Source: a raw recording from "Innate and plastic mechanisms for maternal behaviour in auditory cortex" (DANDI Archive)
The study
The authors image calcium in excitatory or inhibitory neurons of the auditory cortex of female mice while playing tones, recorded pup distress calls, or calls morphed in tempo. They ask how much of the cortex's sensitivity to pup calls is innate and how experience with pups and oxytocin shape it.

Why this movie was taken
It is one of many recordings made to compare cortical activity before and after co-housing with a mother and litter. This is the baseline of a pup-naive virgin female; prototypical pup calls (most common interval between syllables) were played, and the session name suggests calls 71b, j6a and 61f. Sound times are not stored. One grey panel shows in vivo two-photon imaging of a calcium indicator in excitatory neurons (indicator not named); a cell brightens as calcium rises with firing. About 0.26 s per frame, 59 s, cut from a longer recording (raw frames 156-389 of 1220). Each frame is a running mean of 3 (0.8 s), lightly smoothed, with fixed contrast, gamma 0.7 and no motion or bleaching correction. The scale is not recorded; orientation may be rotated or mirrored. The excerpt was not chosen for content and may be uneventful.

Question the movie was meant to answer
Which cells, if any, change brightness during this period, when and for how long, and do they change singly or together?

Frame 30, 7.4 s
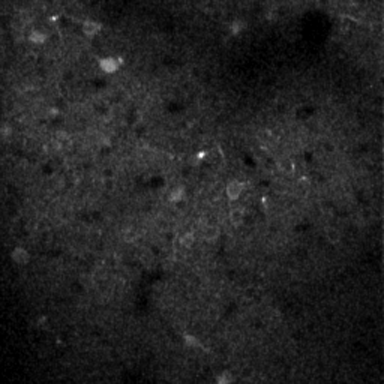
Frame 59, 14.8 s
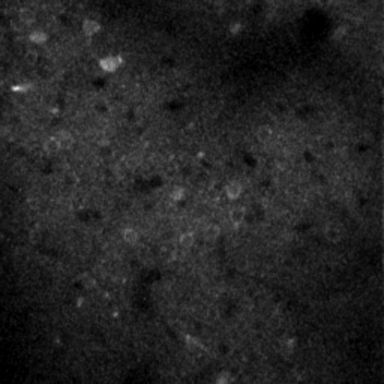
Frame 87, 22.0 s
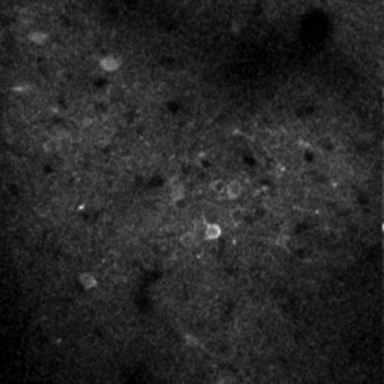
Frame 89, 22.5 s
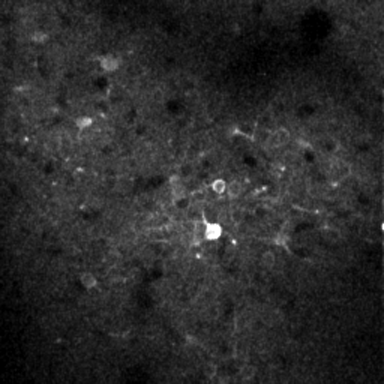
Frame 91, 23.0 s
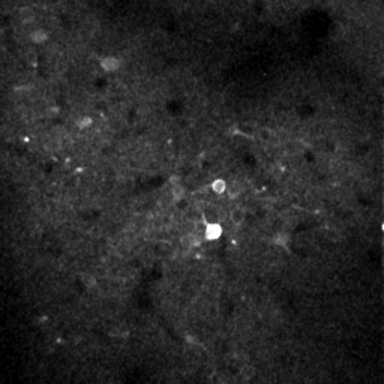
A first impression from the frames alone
A second partial ensemble seems to recur at about 7 s and 26.6 s. Seen: at 7.4-8.4 s an isolated point, a short oblique segment, the upper resting ring cell and points near the far soma's later process are lit. At 26.6-26.9 s the same oblique segment, the same point beside the cluster, the upper ring cell and the far soma's process area light again. The far soma itself is only faint at 8.4 s but strong at 26.9 s. The notes treat these as unrelated turns. Inference: this may be a different assembly with about 19-20 s between activations, so the apparently staggered activity may be several recurring groups.

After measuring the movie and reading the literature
Flashing specks may be one hidden nerve cell
Four small bright specks in a mouse's hearing cortex flash together in nearly every event across three short recordings, which fits pieces of one nerve cell crossing the imaged slice better than a group of cells, although no traced connection was available to prove it.

The first reader saw small structures light at about 7 s and again at 26.6 s, and suggested a second assembly of cells. No z-stack or sound times exist, so neither the anatomy nor the trigger can be settled here. The lights are real, but the proposed group does not hold.

After registration, an oblique segment and a point beside the central cluster sit at the same pixels both times, and two spots to the right flash with them (r 0.89-0.93). They brighten five times in the minute, at 5.6, 7.7, 25.9, 28.4 and 48.1 s, so the supposed 19-20 s recurrence is a gap between bursts.

The other proposed members fall away. The ring cell joins 0 of 19 group events across three movies. The far soma passes threshold near 3 of 5 events in this movie, but lags the spots by about a second, and joins 0 of 14 in the other two. The brightest point at 7.4 s flashes only once in this clip.

Two other recordings of the same field, with other call sets, show the four specks together again. When an event is defined from three of them, the fourth fires in 64 of 69 tests, and 55 of 56 of their own strong events are shared. Four of the five misses are the segment, all in one movie. Two fainter sites join in only 11 and 7 of 19 events, so they are probable members at most. A seed map finds these six sites and nothing when the seed is shifted in time; unseeded clustering finds the four in each movie. Movement does not explain it, as far as displacement and sharpness can tell.

The simplest reading is pieces of one neuron, probably dendrites, cut by the imaging plane. That is inference from shared timing. Averaging over 0.8 s hides short delays and would merge close events, so a tight group of several fibres remains possible, at roughly one in ten. The comparison with the field's large burst is weak: its cells separate in one movie but do not burst in the other. A branch tree beside the far soma follows it in only one of three movies, so its owner is also unknown.

Traced branches of single layer 5 neurons in visual cortex correlate at 0.92 on average (PMC6974354), and such disconnected pieces are known to need grouping (PMC12121936). Nothing is left as new beyond this instance in one mouse. The source paper's full text was not available. The practical lesson is that counting such specks as cells could create a false assembly.

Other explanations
1. Second multi-cell assembly including ring cell and far soma (first reader). For: far soma passes threshold near 3 of 5 main-movie events; far soma-segment r 0.35, p 0.02; weak r in other movies. Against: ring 0/19, far soma 3/19 events, and a far-soma delay of about 0.8-1.3 s. About 5%.
2. Several different neurons or axons with rigid common input, without the two somata. For: fragments are disconnected, about 83 px apart; some misses in 187; timing finer than 0.8 s is hidden. Against: near-complete participation, lag zero, one component, in three movies. About 12%.
3. Independent responses to the same calls. For: calls were playing; some gaps are near 18-20 s. Against: intervals are irregular (2-20 s) and neighbouring cells do not follow. Sound times are absent, so not testable. About 3%; calls could still drive the single neuron.
4. Movement or shared background. Against: r with displacement 0.02, -0.17, -0.26; frame mean -0.17, -0.03, 0.01; axial-movement proxies: template correlation 0.07, -0.06, 0.22 and sharpness -0.19, 0.07, 0.14. About 3%; axial movement is only tested by proxy.
5. Far soma's own dendrites. Against: 0 of 14 group events with the far soma in the other two movies. About 2%. The branch tree at (318,157), which fires with the far soma in the main movie (r 0.88), does not follow it in 189 or 187 (-0.14, -0.08); it follows the soma at (178,253) better there (0.37, 0.63). So that tree's owner is also open.

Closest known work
NEAREST, opened: PMC6974354 (eLife 2019; passages). Single-plane two-photon imaging of mouse V1 layer 5 apical branches: branches of one neuron in a field correlate at mean r 0.92 (25 fields, 14 neurons), shuffled -0.04. Same: separate in-plane pieces with one time course and similar r. Differs: visual cortex, sparse label, 120 Hz, neurons reconstructed from z-stacks; here identity is inferred. Nothing in the phenomenon is left as new; only this instance in auditory cortex.
PMC12121936 (eNeuro 2025; passages opened): axons and dendrites go in and out of the field so one structure appears as disconnected ROIs, over-represented if not grouped; groups at r 0.8. Differs: hippocampal axons.
PMC8376248 (eLife 2021; passages opened): recurring layer 2/3 ensembles in visual cortex over weeks, from soma-sized ROIs; the kind of result the first reader proposed.
PMC10499203, PMC12685297 (openings only): auditory cortex ensembles; not opened.

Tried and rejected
First ROIs for spots A and B were 2-3 px off and gave falsely low r (0.48-0.58 for spot A); recentred. Spearman on whole traces was diluted by noise between events (fragments 0.37-0.82).
My first draft said the tree at (318,157) belongs to the far soma; withdrawn, because the link holds in only 1 of 3 movies. It also used the burst's low r in 187 as strong contrast; withdrawn, because the burst does not occur there. It said no bright fragment drops out; the segment does in 187.
A 19-20 s cycle was checked: 189 intervals 2.3, 9.7, 18.4, 6.4, 6.4 s; 187 19.7, 13.3, 6.1, 4.1 s; no steady period. The event list for 187 depends on threshold (4 to 9 events).
PROCESSING: the 3-frame running mean smears events over 0.8 s and raises correlation between structures active within that time, so it could merge nearby events of different cells; it applies equally to the random ROI pairs and shifted-seed nulls, which stay low. It cannot place the same pixels together repeatedly. Gamma was inverted before measuring; clipping affects bright somata, not these specks. The excerpt is 232 of 1220 raw frames, so two apparent recurrences can come from a short window.

